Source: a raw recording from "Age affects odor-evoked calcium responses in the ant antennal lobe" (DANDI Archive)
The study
The authors image calcium in the antennal lobe of living clonal raider ants (Ooceraea biroi) about two weeks old (nurse-like) or two months old (forager-like), given general odorants, alarm pheromones or paraffin oil solvent, to ask whether odour coding differs with age.

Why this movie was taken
It is one of many recordings covering ages, odours and two concentrations (3% or 48%), not chosen for what it shows. A 15-day-old worker gets 3% isopropanol, a general odorant, triggered from 2.4 to 7.4 s. GCaMP6s reports calcium in Orco-positive olfactory sensory axons in the glomeruli. Two-photon, right lobe; up is lateral, right is anterior (the picture may be rotated or mirrored). Top row: mean of 4 planes 25-70 µm deep; bottom: 4 planes 85-130 µm deep, contrast set separately. Left: fluorescence. Right: change from the mean of the first 3 volumes (dark grey none, brighter a rise, darker a fall). 40 volumes, 1.21 s apart, 0-47.18 s; 0.385 µm per pixel. Only 8 of 33 planes are used, so some glomeruli are missed. Planes are aligned in x and y only: depth shifts can cause flicker or lobe-wide mottling, and bleaching slow dimming.

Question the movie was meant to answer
Does calcium in the glomeruli change around the odour, and if so where, when and for how long?

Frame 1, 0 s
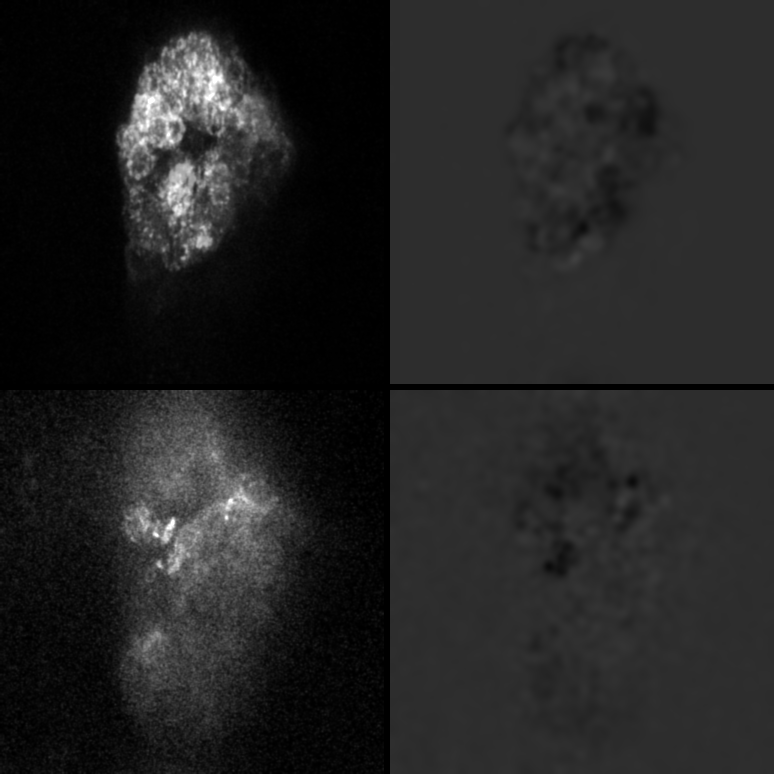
The Orco-positive sensory neurons are at rest, about 2.4 s before the isopropanol is triggered. Their cell bodies lie in the antenna, and what we see is their axon terminals, which sort by receptor type into glomeruli and there excite projection neurons and local interneurons. When an odorant opens Orco-containing receptor channels, spikes reach the terminals and calcium enters; GCaMP6s reports that entry, slowly enough to outlast the spikes. The experiment asks which glomeruli a 3% general odorant recruits in a young worker, and for how long.

Resting GCaMP6s already outlines the superficial lobe as packed, rounded glomeruli. Several have bright rims and dimmer centres, probably because sensory axons end mainly in the outer shell, as in other insects. The dark gap among them is probably unlabelled neuropil or tracts. Deeper, a few bright strands, possibly axon bundles, and faint glomeruli stand out from a scattered haze.

No glomerulus shows a clear rise. Patchy dips appear along the anterior and medial parts of the superficial lobe and over the bright deep structures. Because this volume is part of its own baseline, they mean only that it is slightly dimmer there than the next two, which fits a small depth shift or spontaneous activity, not an odour response.

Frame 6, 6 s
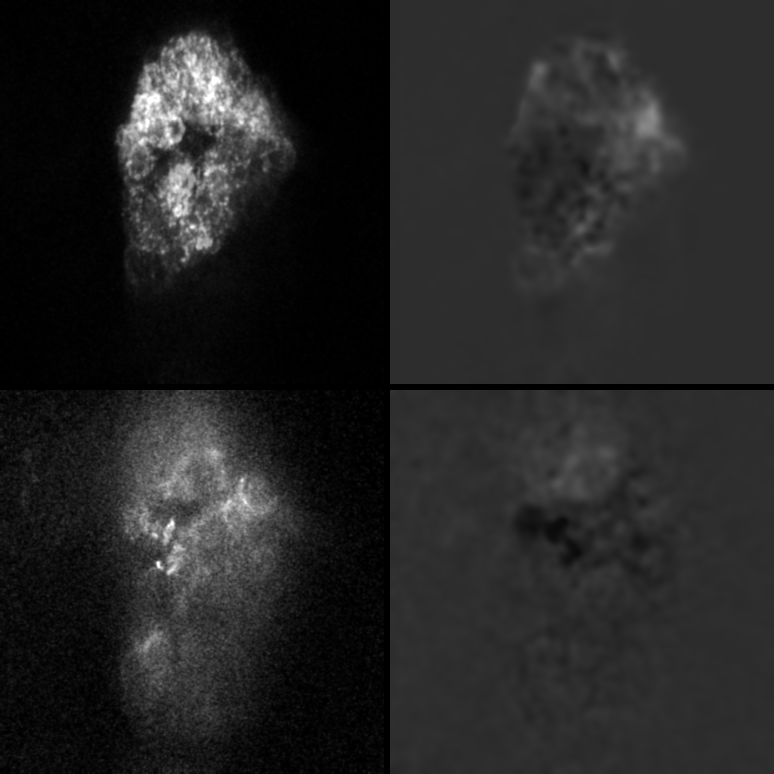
The first sign of an isopropanol response probably appears at 6 s, about 3.6 s after the odour was triggered. Glomeruli across the lateral part of the superficial lobe brighten together, by roughly 10 to 20% where the rise is clearest, as calcium entering their sensory terminals would make them. At 4 and 5 s they show only the patchy flicker seen before the trigger, so the lag would cover odour travel to the antenna and the reporter's own rise. The fine pattern of these lateral glomeruli stays the same as they brighten, which favours calcium over new tissue moving into the planes. The deep planes brighten laterally too, but diffusely and beyond the lobe's outline, so part of that light may come from the glomeruli above.

A movement happens in the same volume and has to be kept apart. The anterior edge of the superficial lobe jumps more strongly, by about a third, while the posterior deep glomerulus and the bright deep strands dim and the fine pattern of the medial lobe changes. The same anterior edge also rose and fell before the trigger, though less strongly, so a tilt of the brain, perhaps from the ant's own movement, explains that edge better than odour does. A real lateral response should stay up in the same glomeruli once the anterior edge settles.

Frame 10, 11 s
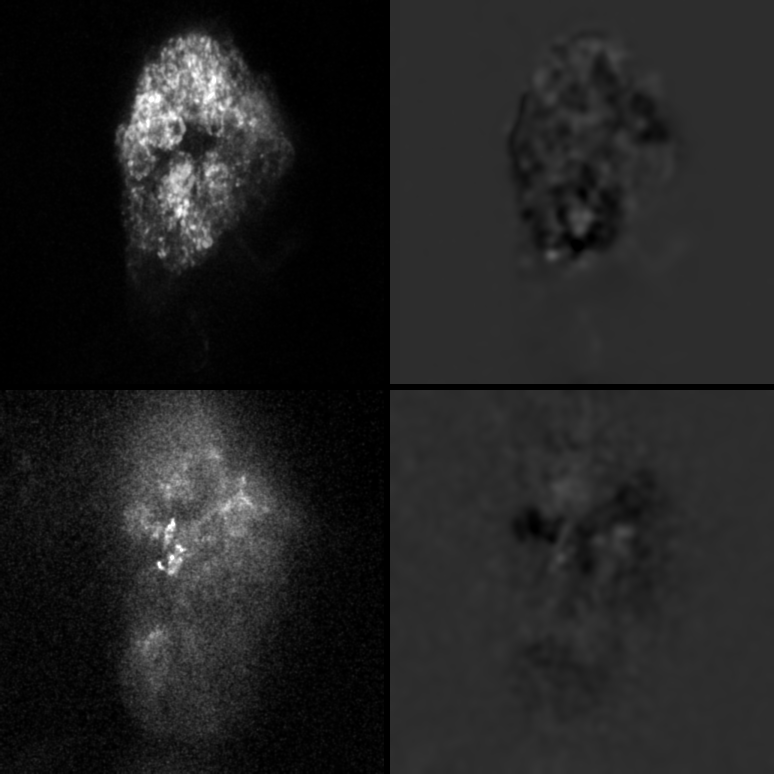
The lateral superficial glomeruli now complete a brief rise and fall that follows the isopropanol, the best evidence so far of calcium entering sensory terminals. They peak at 7 s, near the end of the odour trigger, at about 20% above baseline in the clearest spots, are still at about 16% at 8 s and 10% at 10 s, and are almost back to baseline by 11 s. They brighten and fade in place, along rims that keep their pattern, as GCaMP6s should when firing stops. In carpenter ants, too, aliphatic alcohols activate particular glomerular clusters (PMC2841603). In another isopropanol recording from this ant, and in one from a different ant, the lateral lobe rises at nearly the same time, but it does not when this ant receives an alarm pheromone. That argues against an air puff as the cause, although no solvent trial was compared.

The anterior edge behaves differently. It loses most of its brightness in one volume, at 7 s, and is below baseline by 10 s, so a shift in depth explains it better.

A small medial patch also brightens, from about 5 s, peaks near 35% at 8 s and is lost by 11 s. It could belong to the response, but dark dips lie beside it and it drops within one volume, so displacement probably contributes. Thin strands outside the lobe at 10 to 11 s show that tissue is still moving.

The deep lateral lobe rises and fades alongside the superficial glomeruli, possibly in part as light from them. By 11 s much of the superficial lobe is dimmer, probably from movement plus some bleaching.

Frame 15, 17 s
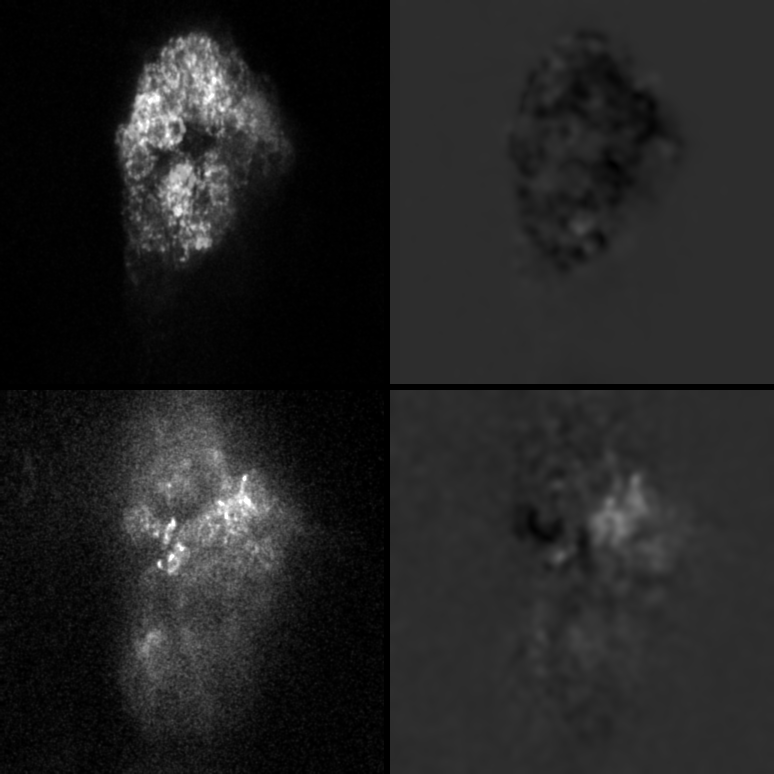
The deep anterior axons brighten sharply at 17 s, about 10 s after the odour trigger ended, but this looks more like tissue moving in depth than a late isopropanol response. The branched strand, probably an axon bundle, and the neuropil beside it come into sharper view within one volume, just as the anterior flank of the superficial lobe dims and draws in. Opposite changes above and below fit a tilt that moves anterior tissue deeper. The bright posterior strands also change shape, now partly enclosing a hollow.

One part is less abrupt: a small patch next to the branched strand, faint at 11 s, is clearer from 13 s and stays through 16 s. Slow calcium entry is possible, but gradual drift would do the same, and dark dips flank it.

The lateral superficial glomeruli, back at baseline by 12 s, slip gradually below it with no second rise, so their response has ended. The medial patch rebounds to nearly 20% at 12 s and is back near baseline by 15 s. A rebound after the lateral glomeruli have fallen quiet points to movement as part of that patch's brightness. The rest of the superficial lobe stays mostly below baseline.

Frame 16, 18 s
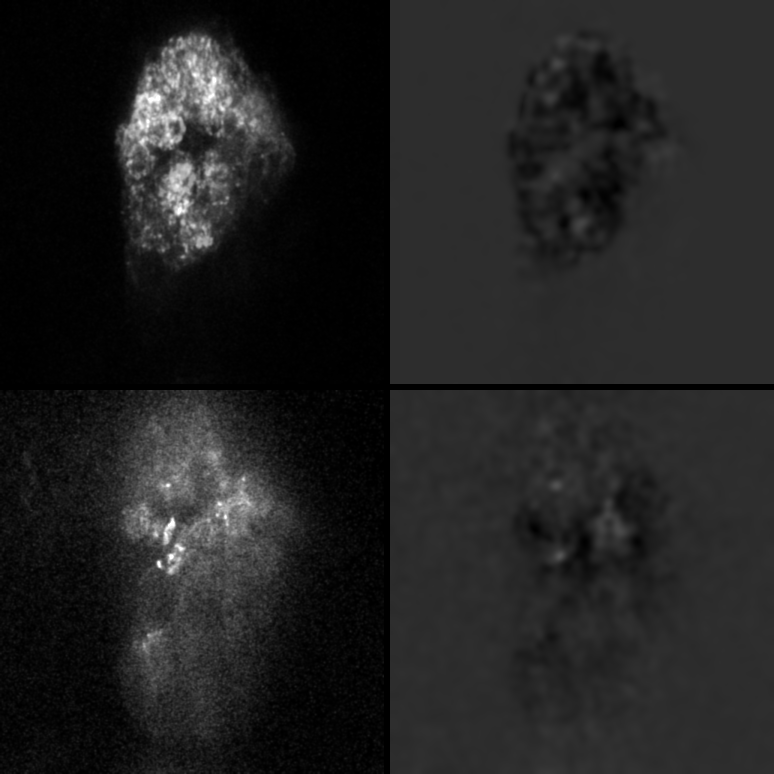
The deep anterior brightening largely collapses within one volume, which supports tissue movement over a late isopropanol response. Calcium clearing from axon terminals should let the same structures fade in place toward rest. Instead, the branched strand loses the extra contrast it had gained, and tissue on the anterior side of the patch goes from above baseline to below it. At the same time the superficial anterior flank partly recovers its outline, so the lobe has probably tilted part of the way back.

A smaller rise survives beside the strand, about where the slower patch stood before 17 s. Sustained calcium in a few terminals remains possible, but dips now border it on both sides, as a lasting displacement would produce.

In the superficial lobe only a small spot among dips is left of the medial patch, with no net rise over the patch as a whole. The lateral glomeruli do not take part in the tilt and stay slightly below baseline, about 11 s after the odour trigger ended.

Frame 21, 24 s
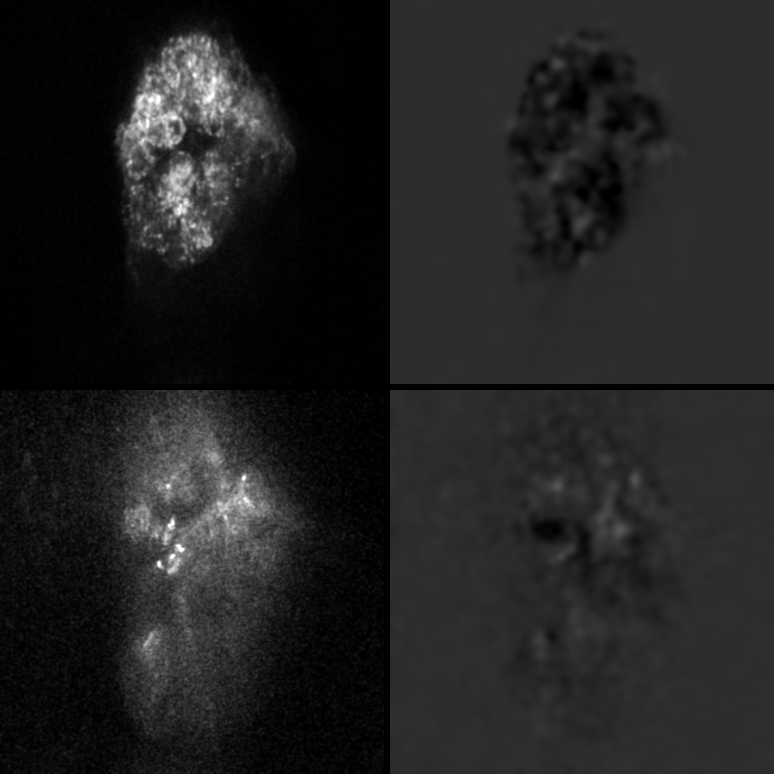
The lobe seems to be rocking between depths rather than signalling isopropanol: its deep anterior axons brighten again at 19 s, about 12 s after the odour trigger ended, and fall back by 21 s. The anterior side of that patch goes from dip to rise to dip in successive volumes, then partly recovers as the branched strand sharpens by 24 s. GCaMP6s in repeatedly firing terminals should not drop below rest so quickly, whereas axons crossing the sampled planes would.

The medial superficial patch reappears for a single volume at 22 s, at about 17%, roughly half its height at 8 s, and is gone by 23 s. Without odour, that return shows that movement alone can brighten this patch, though not that it explains all of the earlier rise. The lobe's medial edge darkens at 19 and 21 s, and a thin curved strand appears briefly outside the lobe at 21 s, so tissue is still moving.

A small rise beside the branched strand and a lateral deep spot persist. Sustained calcium is not excluded, but a lasting shift is likelier. Superficial glomeruli, including the lateral ones, remain mostly below baseline, probably from displacement plus bleaching.

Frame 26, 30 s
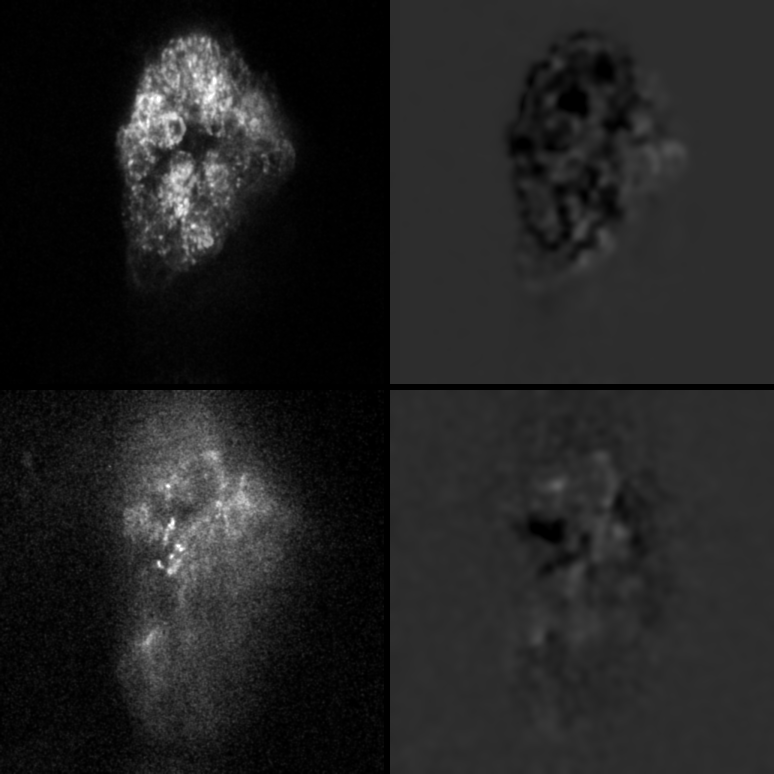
The lobe is still shifting in depth: by 30 s, about 23 s after the odour trigger ended, the superficial anterior tip brightens with a rounded outline, while deeper a ring-like glomerular outline shows laterally. A rise at the anterior tip without odour strengthens the view that the anterior part of the 6 s change was movement. The lateral superficial glomeruli tell the opposite story. They stay flat and below baseline through every swing of the tip, with no echo of their rise at 6 to 10 s, which supports reading that rise as isopropanol-driven calcium.

The path of the movement is uneven. The deep anterior axons are bright at 25 s, weaken at 27 s and drop partly below baseline at 28 s as the superficial tip rises. The tip falls at 29 s and rises again at 30 s, too erratically for GCaMP6s decay.

The small lateral deep spot persists, as does a weaker rise beside the branched strand, so steady local calcium remains possible. The dip over the posterior deep lobe also lasts, however, which favours a lasting displacement. The medial superficial patch does not return; the medial edge darkens at 27 to 29 s, then shows a thin bright rim at 30 s.

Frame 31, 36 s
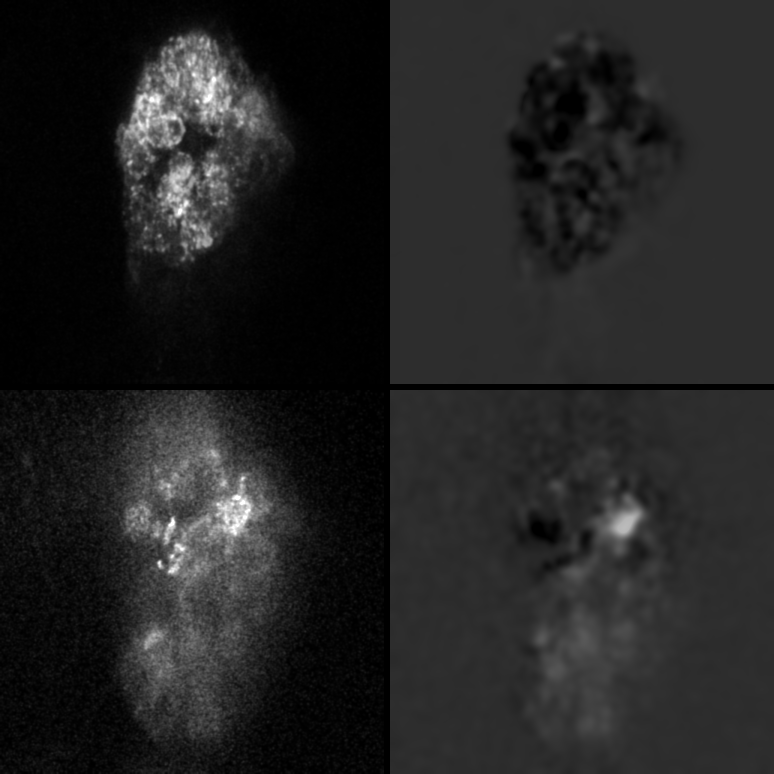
A single rounded glomerulus in the deep anterior lobe becomes the brightest change so far, about 29 s after the odour trigger ended, far too late for a simple isopropanol response. At 31 s one more rocking movement passes, with the branched strand and the medial superficial patch brightening for a single volume. The tissue at the strand's base is partly below baseline at 33 s, recovers at 34 s, then climbs through 35 and 36 s until a compact, granular glomerulus stands out, almost half again as bright as at the start.

Spontaneous firing in one receptor type's axons could load its terminals with calcium over a few seconds, and this steadier build-up in one glomerulus fits that better than the earlier jumps did. The lateral and posterior deep lobe do not brighten with it, and the superficial lobe changes no more between volumes than usual, so there is no sign of the whole lobe shifting at this moment. A local tilt is still possible: the superficial anterior tip loses its rim, and a diffuse rise begins through the deep medial tissue. Calcium and movement therefore stay open as explanations.

Superficial glomeruli stay mostly below baseline, with no delayed response.

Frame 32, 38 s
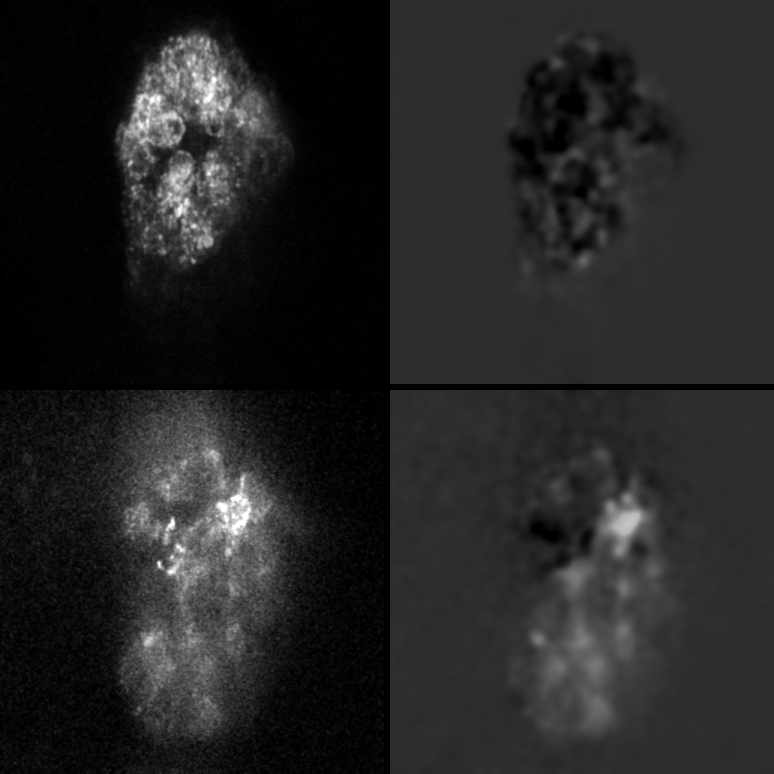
The deep medial lobe joins the anterior glomerulus and brightens over about two volumes, roughly 30 s after the odour trigger ended. The diffuse rise seen at 36 s about doubles and resolves into patches and streaks, where rounded, glomerulus-like outlines emerge from the haze. The rise is not lobe-wide: the deep lateral glomeruli stay near baseline and the dip over the posterior deep lobe is unchanged. New outlines over so broad an area could mean that brighter, shallower tissue has tilted into the deep planes on the medial side. Calcium rising in several glomeruli that were dim at rest would also reveal their outlines, and nothing here separates the two.

The anterior glomerulus stays bright and keeps the rounded, granular outline it had at 36 s, while small lateral knobs and a medial tail brighten beside it. Its stable core fits calcium in one receptor type's terminals, perhaps with neighbours joining, whereas the added parts could equally be tissue entering the planes.

Superficial glomeruli remain mostly below baseline, apart from a slight rise at the medial tip.

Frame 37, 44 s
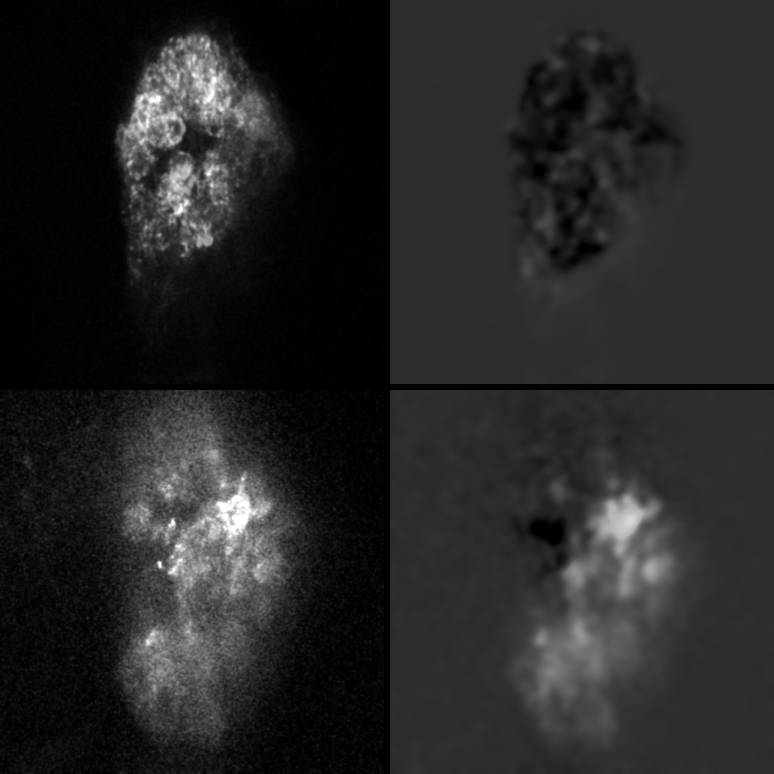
The deep anterior and medial lobe stays bright for several seconds and climbs to its highest level at 44 s, about 36 s after the trigger ended and so not a simple isopropanol response. The anterior glomerulus reaches about 70% above baseline without the gradual fade of a single calcium transient. Its granular core keeps much of the pattern it had at 38 s, while an arm extends anteriorly from about 40 s and the surrounding dips largely fill in. A second rise just anteromedial to it builds steadily over several volumes into a compact spot, approaching 50%.

Sustained firing in two or more receptor types could produce this slow, local build-up. Movement remains a rival, because some anatomy still shifts: the rounded medial outlines blur into haze, and the superficial medial tip flickers at 40 s, then darkens and draws in. If the lobe has partly sunk, shallower neuropil would enter the deep planes. But the lateral glomeruli at both depths and the dip over the posterior deep lobe hardly change, so a simple sinking of the whole lobe does not fit. Superficial glomeruli still show no delayed response.

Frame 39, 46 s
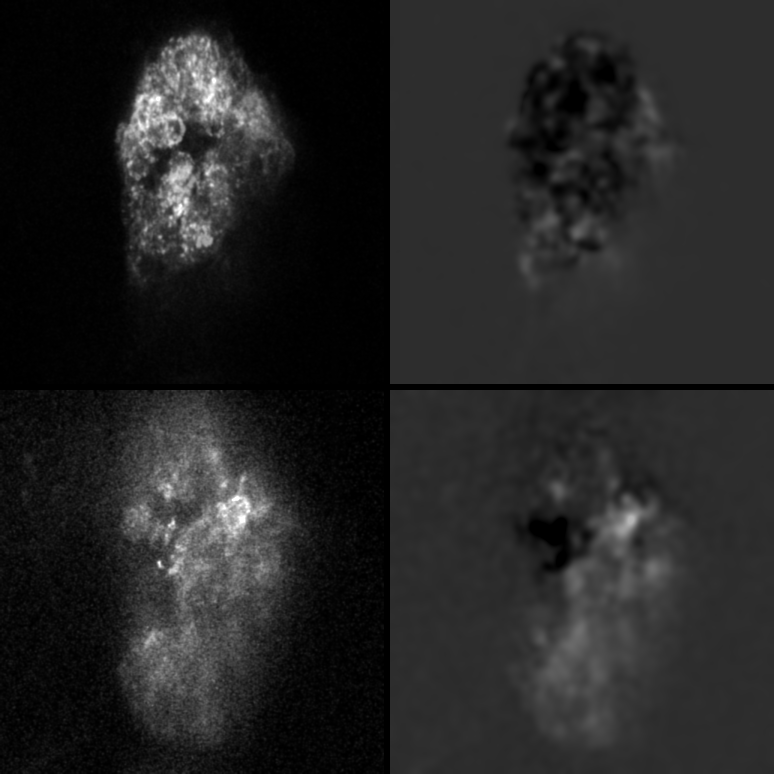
The lobe tilts again at 46 s, on top of the raised deep signal. The deep anterior glomerulus falls from about 70% above baseline at 44 s to about 40%, and its granular rim and dimmer centre show once more, much as at 36 s, while a dip returns on its anterolateral side. The anteromedial spot and diffuse medial rise weaken too. At 46 s the superficial anterior and medial edges go from below baseline to slightly above it, the opposite of the deep change.

The glomerulus dims without losing its outline, which calcium clearing from its terminals could explain. The superficial recovery in the same volume needs movement as well, so at least part of the deep fall is probably tissue tilting back.

With the recording almost over, the deep anterior and medial lobe is still well above baseline, and the lateral superficial glomeruli have shown no second rise since the one that followed the isopropanol.

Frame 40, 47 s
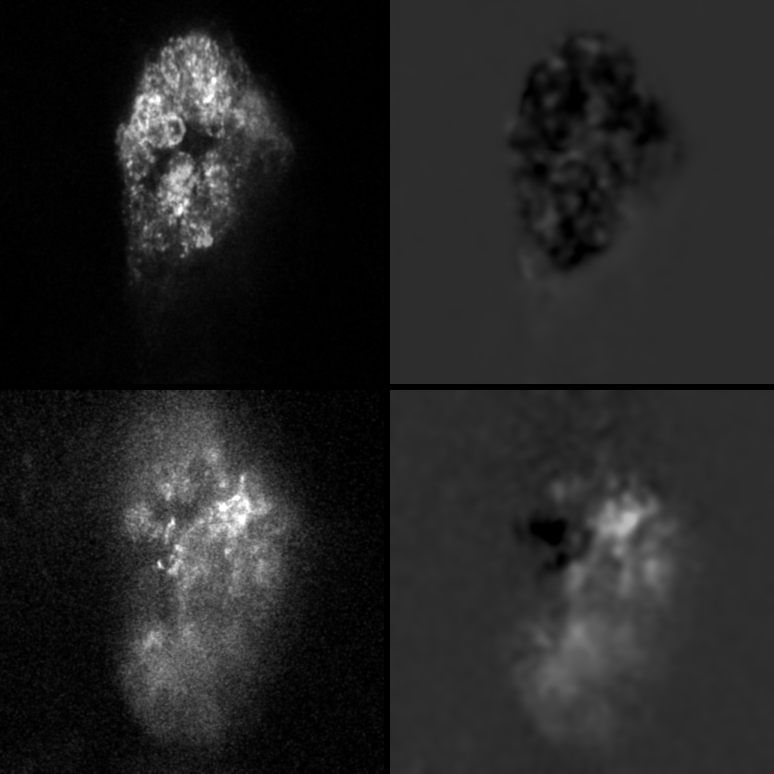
The lobe tips back within one volume, so the tilt at 46 s was a brief excursion. The superficial anterior flank and medial edge fall from slightly above baseline to clearly below it. Meanwhile the deep anterior glomerulus brightens again into a broader patch, and the rises anteromedial to it and in the medial haze strengthen. These opposite changes at two depths, about 40 s after the odour trigger ended, fit tissue rocking through the sampled planes. The rocking explains the jumps from volume to volume better than it explains the level they ride on, because the deep anterior and medial lobe has stayed raised since about 36 s without a matching change in the lateral or posterior deep lobe. Spontaneous firing or a lasting local displacement could hold it there.

The recording ends with one convincing candidate for an isopropanol response: the lateral superficial glomeruli, which rose at 6 s, peaked at 7 s and faded in place by 11 s. The medial superficial patch at 7 to 10 s may be part of it, but movement brightened that patch at other times too. Further responses could be hidden by the movement or lie in planes not shown.

